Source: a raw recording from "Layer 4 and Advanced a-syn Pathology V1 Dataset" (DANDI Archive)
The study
Alpha-synuclein preformed fibrils, which seed Lewy-like aggregates, were injected into mouse primary visual cortex (V1). Neuronal calcium was then imaged in vivo, in layer 4 at 3-6 months after injection and, in other mice, at an advanced stage of pathology.

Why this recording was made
It is one of many runs collected to follow activity; nobody chose it for what it shows. It is a spontaneous run in live Scnn1a-Cre:GCaMP8s mouse 1805, 5 months after injection; the file does not say whether this mouse received fibrils or was a control. Two-photon imaging shows GCaMP8s, targeted mainly to layer 4 excitatory neurons; it brightens when they fire and does not label aggregates. Left: fluorescence, fixed contrast. Right: same field, rise above each pixel's 30th percentile in this clip (dF/F), black 0% to white +96%; fine speckle is noise and embossed edges are tissue motion. The clip is an excerpt (raw frames 1331-1930 of 3000, 10 per second), four averaged per frame, so 0.4 s per frame, 0 to 59.6 s. Frames were rigidly aligned and smoothed; brief events may be blurred. Scale is not recorded, and the picture may be rotated or mirrored.

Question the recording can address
What calcium activity, if any, occurs in this field during a spontaneous run, and where and when?

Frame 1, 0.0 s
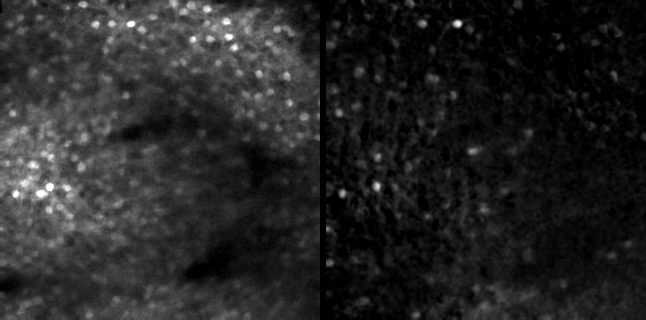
These are excitatory neurons of mouse visual cortex, mostly layer 4 cells that carry GCaMP8s through the Scnn1a-Cre driver. In the intact circuit they receive thalamic input and excite one another, while local inhibition keeps firing sparse. Each spike opens voltage-gated calcium channels, and the calcium that enters binds the sensor, so a soma brightens quickly and fades as calcium is pumped out. With no stimulus programmed, the run probes ongoing activity, which in awake mice usually varies with arousal and movement. Alpha-synuclein aggregates could alter it by impairing synapses or excitability, but this mouse's treatment is unknown and the sensor does not show aggregates.

Labelled somata stand out most in two patches, with a dimmer region between them crossed by dark, elongated gaps, probably the shadows of blood vessels. Resting brightness also depends on sensor expression and depth, so it does not by itself mark the active cells.

At this moment activity is sparse: a handful of scattered somata, including some in both patches and one in the dim region, are well above their own baseline, while most neurons are near theirs. Faint crescent-edged signals around other cells fit slight tissue displacement better than firing. Nothing yet suggests a population-wide event.

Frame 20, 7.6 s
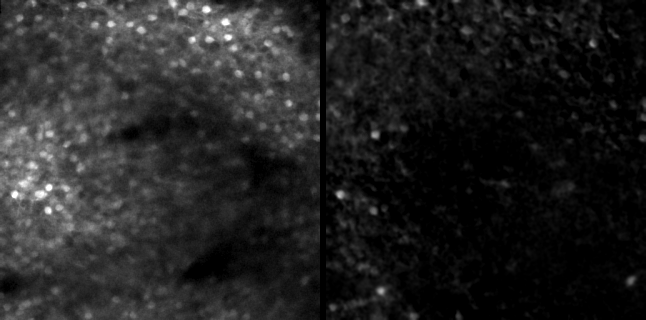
Activity passes from one small set of neurons to another, without recruiting the whole field. Several cells active at the start, including one in the left-hand bright patch, sink toward baseline by 2.4 s as calcium is cleared. By 4.0 s other somata in and around that patch have risen. One peaks near 6.4 s and is dimmer by 7.6 s, while another stays raised throughout. Because GCaMP8s signals usually decay within about a second, these plateaus probably reflect repeated spiking rather than one spike. A neuron at the patch edge that was bright at the start has faded and is bright again now, so the same cell can be re-engaged.

At 4.0-4.4 s a hazy rise fills the lower part of the patch and is largely gone by 5.2 s. It is confined to that spot while resting somata in the patch keep their contrast, so brief shared input to local dendrites and axons, or out-of-focus cells, explains it better than a focus shift. A weaker haze follows over the upper patch and far side at 4.8 s, so local input probably visits different places in turn. The near-blank field at 1.2 s is a fall of 10-18% in diffuse signal with resting somata losing little contrast, which fits quieter neuropil more than movement.

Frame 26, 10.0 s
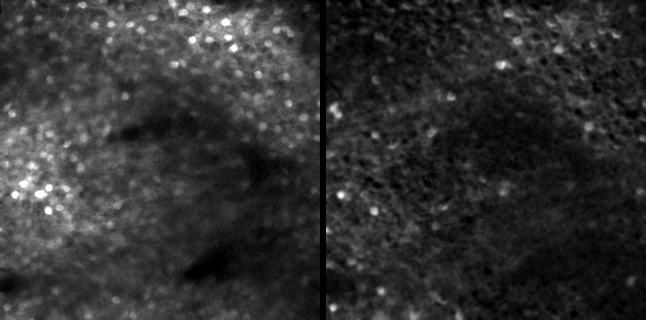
One neuron in the left-hand patch fires a strong burst, and then activity broadens. Its soma jumps at 8.0 s, when thin processes radiating from it also light up. These are probably proximal dendrites filled with calcium by back-propagating spikes. They fade by 8.4 s while the soma stays bright past 9.2 s; thin dendrites generally clear calcium faster because they have more membrane per volume, although continued weaker firing could add to the difference. A neighbouring soma stays raised throughout, so its drive is sustained.

After a low in the surrounding signal at 8.8 s, the neuropil rises on the left at 9.6 s and into the upper patch by 10.0 s. A pair of cells at the left edge and a few others between the patches rise with it, then one at the upper patch's lower margin. Many cell-sized spots stay dark within the haze, which suggests shared input that fires only a minority. Embossed edges show movement too, so part of the haze may be a focus shift.

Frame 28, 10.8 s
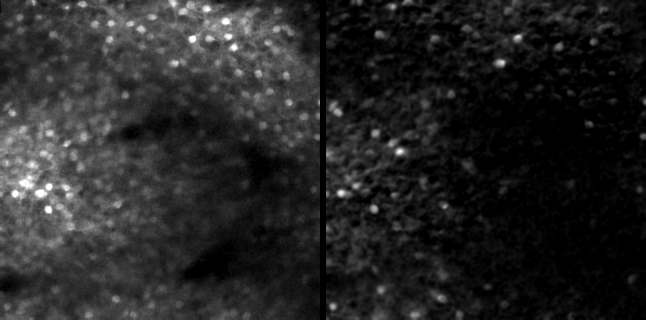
The shared excitation peaks locally and then recedes, leaving a few neurons still active. At 10.4 s the neuropil along the upper border of the left-hand patch brightens as a band reaching into the dimmer region, and two neighbouring somata there rise sharply together. A thin process beside them also lights up, probably a dendrite or axon, though I cannot trace it to either cell. Such local coincidence favours a common synaptic volley, with mutual excitation possible; 0.4 s sampling cannot show which cell led.

By 10.8 s the haze has fallen to near baseline in the upper patch, the dim region and the far side, but about half of it remains in the left-hand patch, so input there outlasts the rest. One of the pair has dimmed, while its partner stays bright, probably because it fired more spikes. Neurons already active in the left-hand patch and at the upper patch's lower margin remain raised, so their firing outlasts the peak. Resting somata keep their contrast through the fall, so withdrawn excitation, perhaps helped by inhibition, explains it better than movement in depth.

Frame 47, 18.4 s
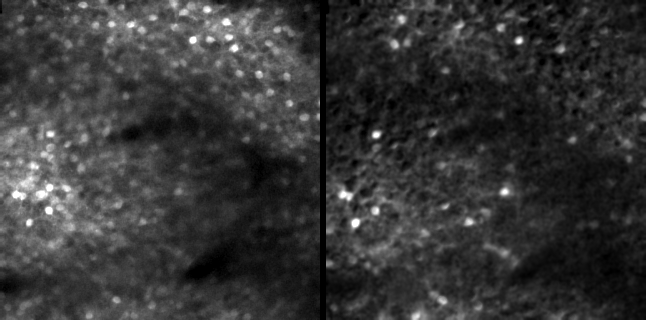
The circuit keeps firing sparsely, then a strong volley confined to the upper patch interrupts it. Two upper-patch somata flare at 12.0 s; one has largely faded and the other dimmed by 13.2 s. A cell beside the left-hand patch peaks around 12.0-13.2 s and declines gradually through 18.4 s, too slowly for one GCaMP8s transient, so it probably keeps spiking at a falling rate.

At 15.2 s the neuropil in the middle of the upper patch lights up within one 0.4 s frame, reaching about 30% above the rest of the field. Several somata inside it rise in the same frame, one very strongly. The haze is still high at 15.6 s and has roughly halved by 16.0 s. Resting somata there stay sharp, so shared synaptic drive to local dendrites and axons, with bursting of a few cells, explains this far better than movement. The strongest soma stays near its maximum to 17.2 s and is weaker by 18.4 s, so it keeps spiking well after the volley.

Neuropil in the lower left-hand patch brightens modestly at 17.2 s and a soma there rises at 17.6 s. By 18.4 s haze reaches the whole field, with newly bright somata in the dim region and a thin process, probably a dendrite or axon.

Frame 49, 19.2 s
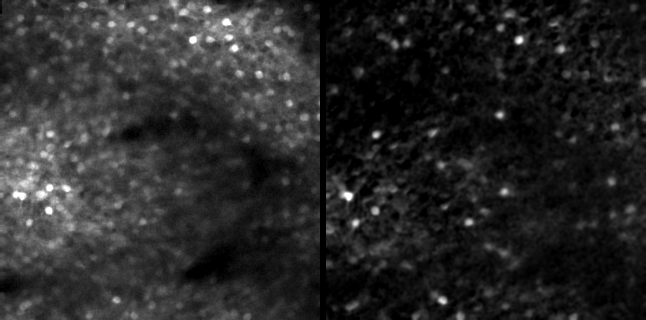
The shared excitation that had built by 18.4 s now subsides, and the set of active neurons shifts rather than shutting off. Neuropil around the left-hand patch falls by about half between 18.4 and 19.2 s but stays above baseline, while on the far side it peaks only at 18.8 s, so input does not end everywhere at once. Somata that were bright at 18.4 s, including one low in the patch and one in the dim region, fade more gradually. Their calcium is probably being cleared after the burst, with some residual spiking. The thin process in the dim region stays bright at 18.8 s, then weakens.

Against this decline, a cell touching the left-hand-patch neuron that burst at 8.0 s strengthens by 18.8 s and stays bright, with short tapering extensions that are probably proximal dendrites. A soma beside the upper dark gap emerges at 18.8 s and brightens by 19.2 s, as does a fainter one on the far side. These late risers argue against a purely synchronous volley. Resting somata remain sharp, so movement is a small part of the change.

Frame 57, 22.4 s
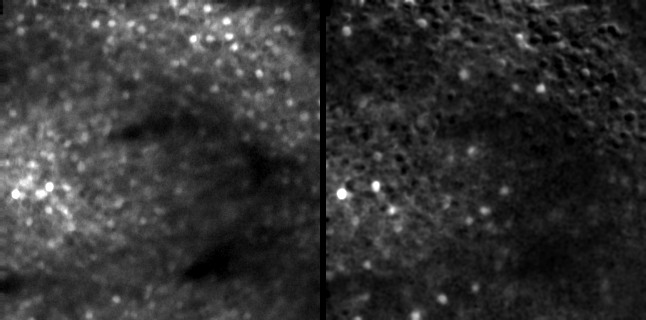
Firing passes between neighbouring cells in the left-hand patch while the rest of the circuit stays sparse. In the touching pair at the patch's edge, both cells are moderately active by 20.0-20.8 s as the one that was bright at 19.2 s fades. Its partner, the neuron that burst at 8.0 s, then surges at 21.2 s and stays intense through 22.4 s, with fine processes around it at 22.0 s that are probably calcium-filled proximal dendrites. Sequential strengthening suggests the two cells differ in input or excitability, though these frames cannot show whether one drove the other. A second soma in the patch rises at 20.4 s and remains bright, probably through repeated spiking, and a third joins at 22.4 s.

In the dim region, one neuron declines after 20.4 s as a neighbour peaks, then fades slowly. Among upper-patch cells, one flares around 20.4-20.8 s and another jumps abruptly at 21.6 s and is declining by 22.4 s.

Neuropil is low in the upper patch at 19.6 s and raised across the field by 22.0-22.4 s, most likely from renewed shared input because resting somata keep their contrast. Embossed outlines across the upper patch at 22.4 s show some sideways movement as well.

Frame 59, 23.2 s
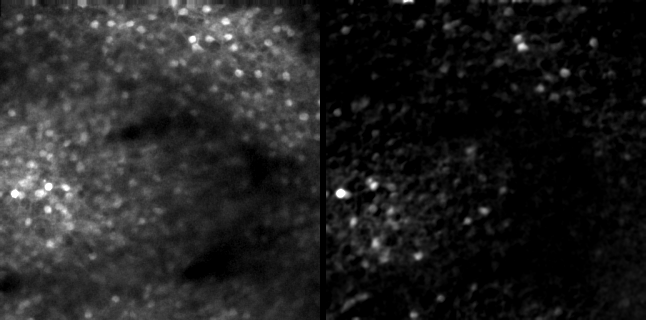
A shared excitation, strongest on the left but present across the field, peaks and subsides, leaving activity in a different subset of cells. At 22.8 s the neuropil is brightest in the left-hand patch and dim region and weaker in the upper patch, with resting somata sharp, so shared synaptic input is the likeliest cause. The patch's bright somata hold or strengthen, and two cells lower in the patch rise.

By 23.2 s the haze has dropped away everywhere within 0.4 s. The patch's third soma dims sharply, probably as its spiking slows and calcium is cleared, whereas the second falls only a little and the left-edge cell stays intense, about two seconds after its surge, which implies continued firing. The two lower cells stay raised, one of them brighter, so they were probably recruited late in the volley. In the upper patch, two adjacent somata and a few others also stand out.

The field shifts sideways at its border, but resting somata keep their contrast, so most of the quieting probably reflects withdrawn input.

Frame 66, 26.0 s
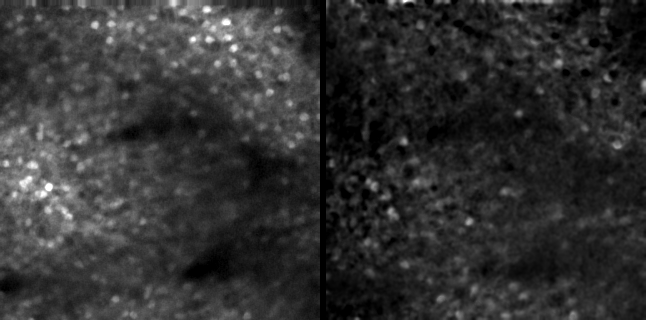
Activity in the left-hand patch winds down after the volley, while tissue movement interrupts the view. At 23.6-24.0 s resting somata across the field blur, and over exactly those frames the left-edge cell drops out; it is intense again at 24.4 s, once focus returns, and still at 25.2 s. Its gap is therefore probably movement in depth, with firing continuing beneath it. Its later fall, from 25.2 s to nothing at 26.0 s, comes with resting somata mostly in focus, so it more likely marks the end of the burst, about five seconds after it began.

The patch's second soma and the lower cells fade by 24.8 s, as expected when spiking slows and calcium is cleared. The third brightens again at 24.0 s before fading, but the blur makes that rise uncertain. A dim-region neuron stays moderately raised, with fluctuations, from 24.0 to 26.0 s, which suggests intermittent firing.

At 26.0 s the neuropil rises across most of the field, most in the lower, dimmer part, with few strongly active somata. This may be broad weak input, but the dark cell-shaped holes in the upper patch indicate that movement contributes there.

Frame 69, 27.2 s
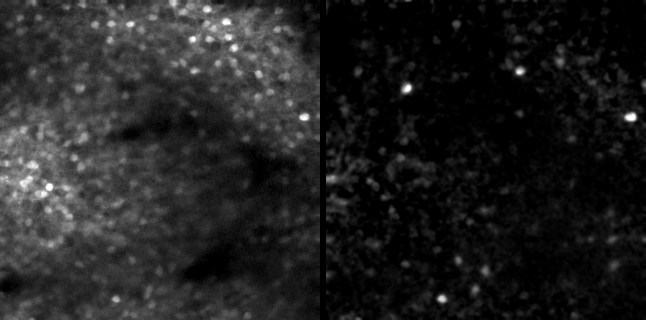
A few widely separated neurons fire strongly together while most of the circuit stays near baseline. A soma at the upper patch's lower margin starts to rise at 26.4 s and is intense at 26.8 s, when a neuron between the patches and another at the far edge of the upper patch also brighten. The far-edge cell climbs further by 27.2 s, probably through continued spiking, while the margin cell begins to dim. A neuron near the bottom of the field, modestly raised since 26.0 s, strengthens as well. Near-coincident onsets so far apart suggest shared drive reaching only the most excitable cells, though chance overlap is possible.

Dark cell-shaped holes at 26.8 s show that the tissue moved, but these somata stay bright after the holes largely clear, so firing explains them better. The movement may reflect the mouse stirring, which in other work can raise V1 activity. The broad haze of 26.0 s falls first on the left and lingers in the upper patch, leaving the case for field-wide input weak.

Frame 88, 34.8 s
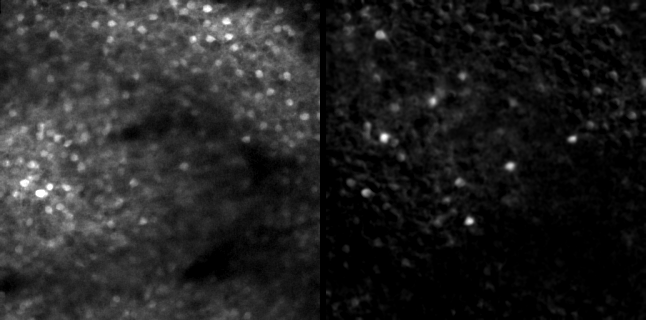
The circuit passes through a quiet phase, then re-engages with a different set of neurons. By 28.4 s the widely separated cells have all fallen, the upper patch's margin cell first, and the diffuse neuropil signal is 10-20% below baseline. The neuron near the bottom lingers to 29.6 s, while a few other cells on the left begin to rise. Resting somata keep their contrast at 27.6-28.0 s while the neuropil around them drops, so withdrawal of shared excitation probably explains the lull, although slight defocus at 28.4 and 29.6 s could deepen it.

Activity returns gradually. A dim-region soma rises by 32.4 s and one in the left-hand patch flares at 32.8 s; the latter peaks at 33.2 s and is already declining when haze spreads through the patch and dim region at 33.6 s. Its firing therefore leads the broader rise. From 33.6 to 34.4 s a cell at the patch's upper edge and several across the dim region brighten in turn and hold to 34.8 s as the haze fades. Such staggered recruitment suggests that recurrent excitation or differing thresholds shape responses to shared input. Embossing shows that movement confounds the weaker signals, particularly in the upper patch, but compact, progressively brightening somata are more likely to be firing.

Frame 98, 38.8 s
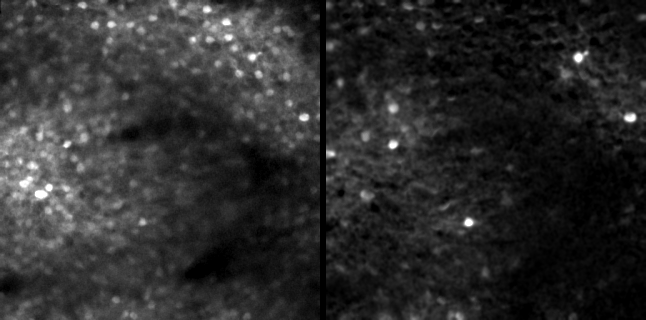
Activity shifts to a local patch of neuropil, the circuit falls quiet, then a few distant neurons fire strongly as broader excitation returns. At 35.6-36.4 s haze builds in the upper left, outside both bright patches, with several dim somata inside it; resting somata stay in focus, so it is probably a local synaptic volley. The cells recruited by 34.8 s mostly fade by 36.8 s as spiking slows and calcium is cleared, and an upper-patch cell that flares at 36.0 s fades more slowly. The neuropil is near or below baseline over most of the field at 37.6-38.0 s, so shared drive has probably been withdrawn. One neuron low in the dim region dips at 36.8 s but strengthens again by 37.6 s, within this lull, which suggests its own input or excitability.

An upper-patch soma with a short process, probably a proximal dendrite, begins rising at 38.0 s and is intense by 38.8 s. A far-edge cell, another at the left-hand patch's upper edge and the dim-region neuron are then intense too. The patch-edge cell is an immediate neighbour of the one bright at 34.8 s, so activity returns there through a different neuron. Haze rises as well, fitting shared input, but dark holes and embossing mean movement contributes.

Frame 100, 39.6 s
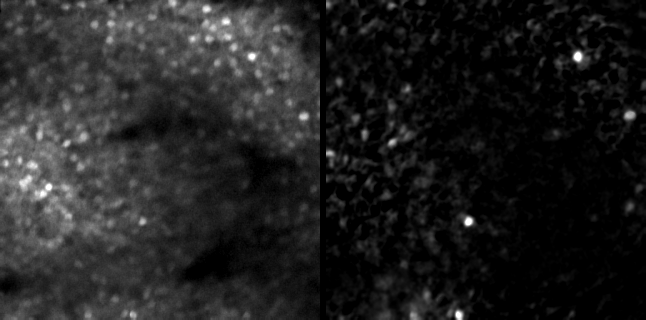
Two of the widely separated neurons keep firing, while the tissue moves and obscures much of the rest. The upper-patch soma and the low dim-region neuron stay intense through 39.6 s, and the latter has been raised for about two seconds, so repeated spiking is more likely than one decaying transient. The process beside the upper-patch soma is still visible at 39.2 s but gone at 39.6 s, either because thin dendrites clear calcium quickly or because it left the focal plane.

At 39.2 s a close neighbour of the bright patch-edge cell rises moderately, and a neuron at the bottom of the field brightens, becoming intense by 39.6 s. Its rise starts before the largest focus change, so it is probably late recruitment.

By 39.6 s the haze collapses and the patch-edge and far-edge cells dim. However, the left-hand patch's brightest resting somata fade too and different structures come into focus, so movement in depth probably explains much of this apparent quieting, especially on the left.

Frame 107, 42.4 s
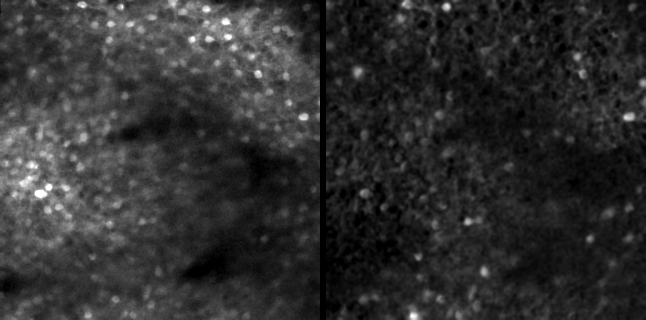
The circuit settles into a real lull, then begins to re-engage through other neurons. The left-hand patch's resting somata are back in focus by 40.0 s, yet most cells and the neuropil stay near baseline through 40.8 s, so withdrawal of shared excitation probably explains more of the quieting than I allowed at 39.6 s.

The upper-patch soma drops sharply by 40.0 s, whereas the low dim-region neuron stays intense, then fades over about two seconds. That is slow for calcium clearance alone and suggests firing at a falling rate. Near the bottom, the neuron bright at 39.6 s fades as a neighbour strengthens by 42.0 s.

Haze returns low in the field at 42.0 s and spreads widely by 42.4 s. Scattered somata brighten with it, including one in the left-hand patch, several low in the dim region and the far-edge cell again. Shared input recruiting a minority fits, but dark cell-shaped holes in the upper patch mean movement contributes to the haze.

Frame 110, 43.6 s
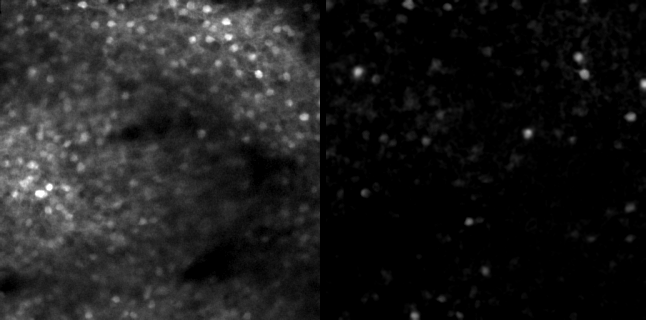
The shared excitation passes its peak and collapses, leaving a scattered set of neurons that fade at different rates, with one recruited late. At 42.8 s the haze is still strong above the left-hand patch while the dark cell holes in the upper patch have softened, so real synaptic input probably underlies much of it. The haze then falls by 43.2 s and is nearly gone by 43.6 s.

The left-patch soma holds until 43.2 s and then dims, and the low dim-region cells also decline, as expected when spiking slows and calcium is cleared; the far-edge cell brightens at 42.8 s and has dimmed by 43.6 s. In contrast, two adjacent upper-patch somata hold steady while the haze around them falls, which suggests firing that outlasts the shared input. A neuron in the upper left keeps a strong signal too. One beside the upper dark gap appears at 43.2 s and is brighter by 43.6 s, so it probably responds to local recurrent input or integrates the volley more slowly. The resting somata remain largely in focus, so withdrawal of drive explains the quieting better than movement.

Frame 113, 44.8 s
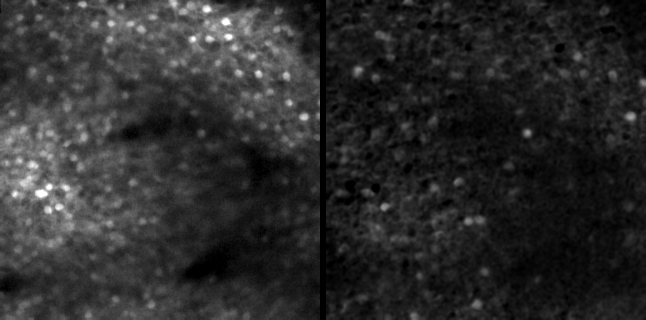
The neurons left active by the last volley wind down at different rates, while a weak new rise begins in others amid tissue movement. The two adjacent upper-patch somata fade over 44.0-44.4 s, as expected once spiking slows and calcium is cleared. The cell beside the upper dark gap stays intense to 44.0 s and then declines gradually, so it probably fired longer. The far-edge cell remains bright throughout, which suggests continued firing.

In the low dim region, one soma stays raised across the interval, and its immediate neighbour, only faint before, reaches similar brightness at 44.8 s. Shared local input or mutual excitation could explain this, but the frames cannot separate them. A cell near the bottom of the field also emerges.

Haze is broad by 44.8 s, but embossing begins at 44.0 s, before it, and some bright resting somata in the left-hand patch now leave dark holes. Movement in depth may therefore explain much of the haze, and perhaps the newly bright soma beside those holes.

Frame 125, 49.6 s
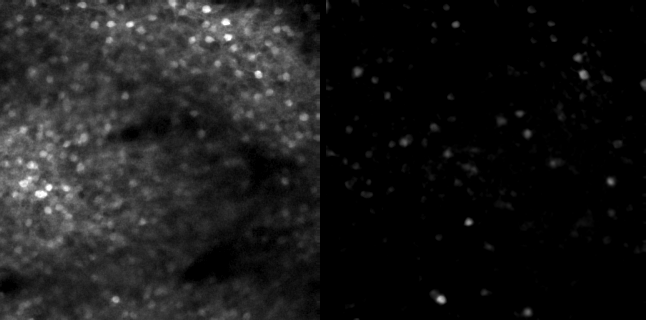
One low dim-region neuron fires persistently through a period of strong tissue movement, and a local volley passes through the left-hand patch before the circuit quietens. The neuron belongs to the pair seen at 44.8 s: it becomes intense by 46.4 s, when its partner is no longer distinct, and remains bright to 48.8 s before weakening. Survival through several focus changes favours repeated spiking over a movement artefact, and the pair's divergence weakens the idea of mutual drive.

Resting somata blur at 45.6 s, sharpen briefly at 46.0 s and blur again to 47.2 s. In the sharp frame at 46.0 s, neuropil low in the left-hand patch stands about 25% above the rest of the field, so shared local input is likely there; the haze of 45.6 s is unreliable. A very strong upper-patch flash at 46.8-47.2 s falls in the worst-focused frames and fades as focus returns, so firing and movement cannot be separated. With resting somata clear again at 48.0 s, several dim-region cells stand out, then mostly fade by 48.8 s.

By 49.6 s the neuropil is below baseline with resting somata in focus, consistent with withdrawn input, while a neuron near the bottom remains bright after rising at 49.2 s.

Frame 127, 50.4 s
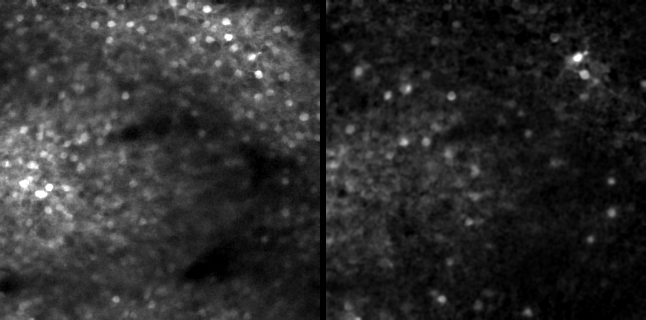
Shared excitation returns from the quiet state of 49.6 s, starting on the left and broadening as new neurons join. Neuropil in and around the left-hand patch rises at 50.0 s, while the far side is still near baseline, then strengthens and spreads into the upper patch by 50.4 s. Resting somata stay in focus with few dark holes, so synaptic input explains this haze better than most earlier ones, though a slight focus shift may add to it.

An upper-patch soma, only modestly raised before, surges at 50.0 s and stays intense. Its short process, probably a proximal dendrite, lights up with it, so its burst begins before haze reaches that area. By 50.4 s several compact somata above the left-hand patch and two on the far side stand out, consistent with later recruitment of a minority.

The low dim-region neuron and the one near the bottom fade meanwhile, probably as spiking slows and calcium is cleared, so this volley engages a different subset.

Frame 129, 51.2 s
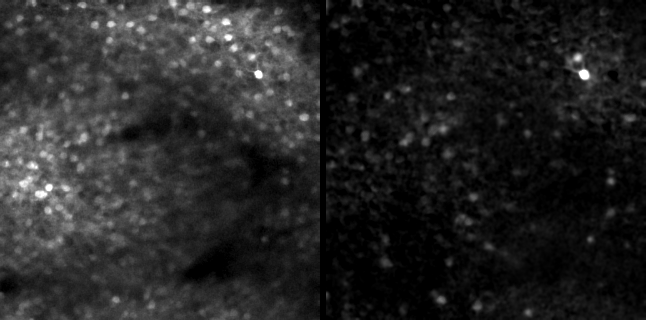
The shared excitation moves across the field and then collapses, while strong firing in the upper patch passes to an adjacent neuron. The soma that surged at 50.0 s fades, whereas its neighbour, already raised at 49.2 s before that surge, is intense by 50.8 s and brightest at 51.2 s. Because the second cell was active first and both grow during the volley, shared local input reaching them with different timing is more likely than one simply driving the other, although these frames cannot exclude excitation between them. The fading soma remains visible beside it, and a fine process beside the second cell, probably a proximal dendrite, lights up as it bursts, so a focus shift is an unlikely cause.

Neuropil halves in the left-hand patch at 50.8 s, where it had also risen first, but peaks only then in the lower field and on the far side, and falls there by 51.2 s. The volley therefore appears to travel or arrive with a delay of about 0.4 s between regions. A small cluster of somata above the patch and a cell below it stand out after the haze drops, probably through late recruitment. Far-side cells begin to fade. Resting somata on the left stay in focus, so the quieting there is probably real.

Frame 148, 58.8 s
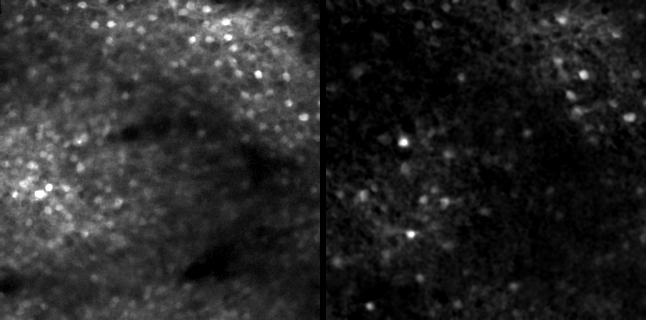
Firing persists in a few neurons while shared excitation comes and goes in different places. The upper-patch soma that took over by 51.2 s stays raised through 58.8 s, weakening by 55.2 s and partly recovering at 56.4 s. Repeated spiking explains this better than one decaying transient. The far-edge cell rises at 51.6 s, is intense at 52.0-52.4 s, fades by 55.2 s and is moderately raised again at 58.8 s.

Haze rebuilds over the upper patch and lower field at 52.0-52.4 s and drops below baseline by 53.2 s. It rises again on the left at 53.6-54.0 s, though embossing makes that episode less secure, and another low follows at 54.4 s. At 55.2 s a lower left-patch neuron brightens with a process beside it, probably a calcium-filled dendrite. By 56.4 s it dims and the process is lost, as a nearby soma strengthens. In the upper patch, haze at 56.0-56.4 s accompanies a sharp rise in another soma beside the persistent one. The neuropil is low on the left at 57.6 s.

Haze then returns first in the upper patch, at 58.4 s, and in both patches by 58.8 s. The lower neuron bursts again, its process faintly visible, and a soma above the left-hand patch becomes intense, as expected if renewed drive recruits a minority.

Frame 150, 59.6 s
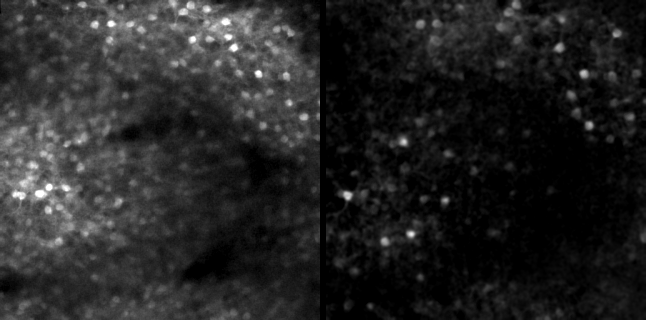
Shared excitation eases in the left-hand patch while a new set of neurons becomes active, so the clip ends in the same rotating, sparse firing. The soma above the left-hand patch stays intense through 59.2 s and is clearly dimmer by 59.6 s; the lower-patch neuron peaks at 59.2 s and then weakens too, as expected when spiking slows and calcium is cleared. A neuron beside the latter brightens by 59.6 s, another local handover whose cause remains unresolved.

At 59.6 s a left-edge cell flares within one frame, with fine radiating processes that are probably proximal dendrites filled with calcium during a burst. It is the cell that was bright at 19.2 s, and its partner, which dominated from 21.2 s, stays only weakly raised, so either member of this touching pair can fire without the other. Several upper-patch somata also rise, one with a short process and one at the lower margin, while neuropil there stays modestly raised. Delayed recruitment by shared input is plausible. Resting somata are equally sharp before and during these rises, so movement in depth is an unlikely cause.

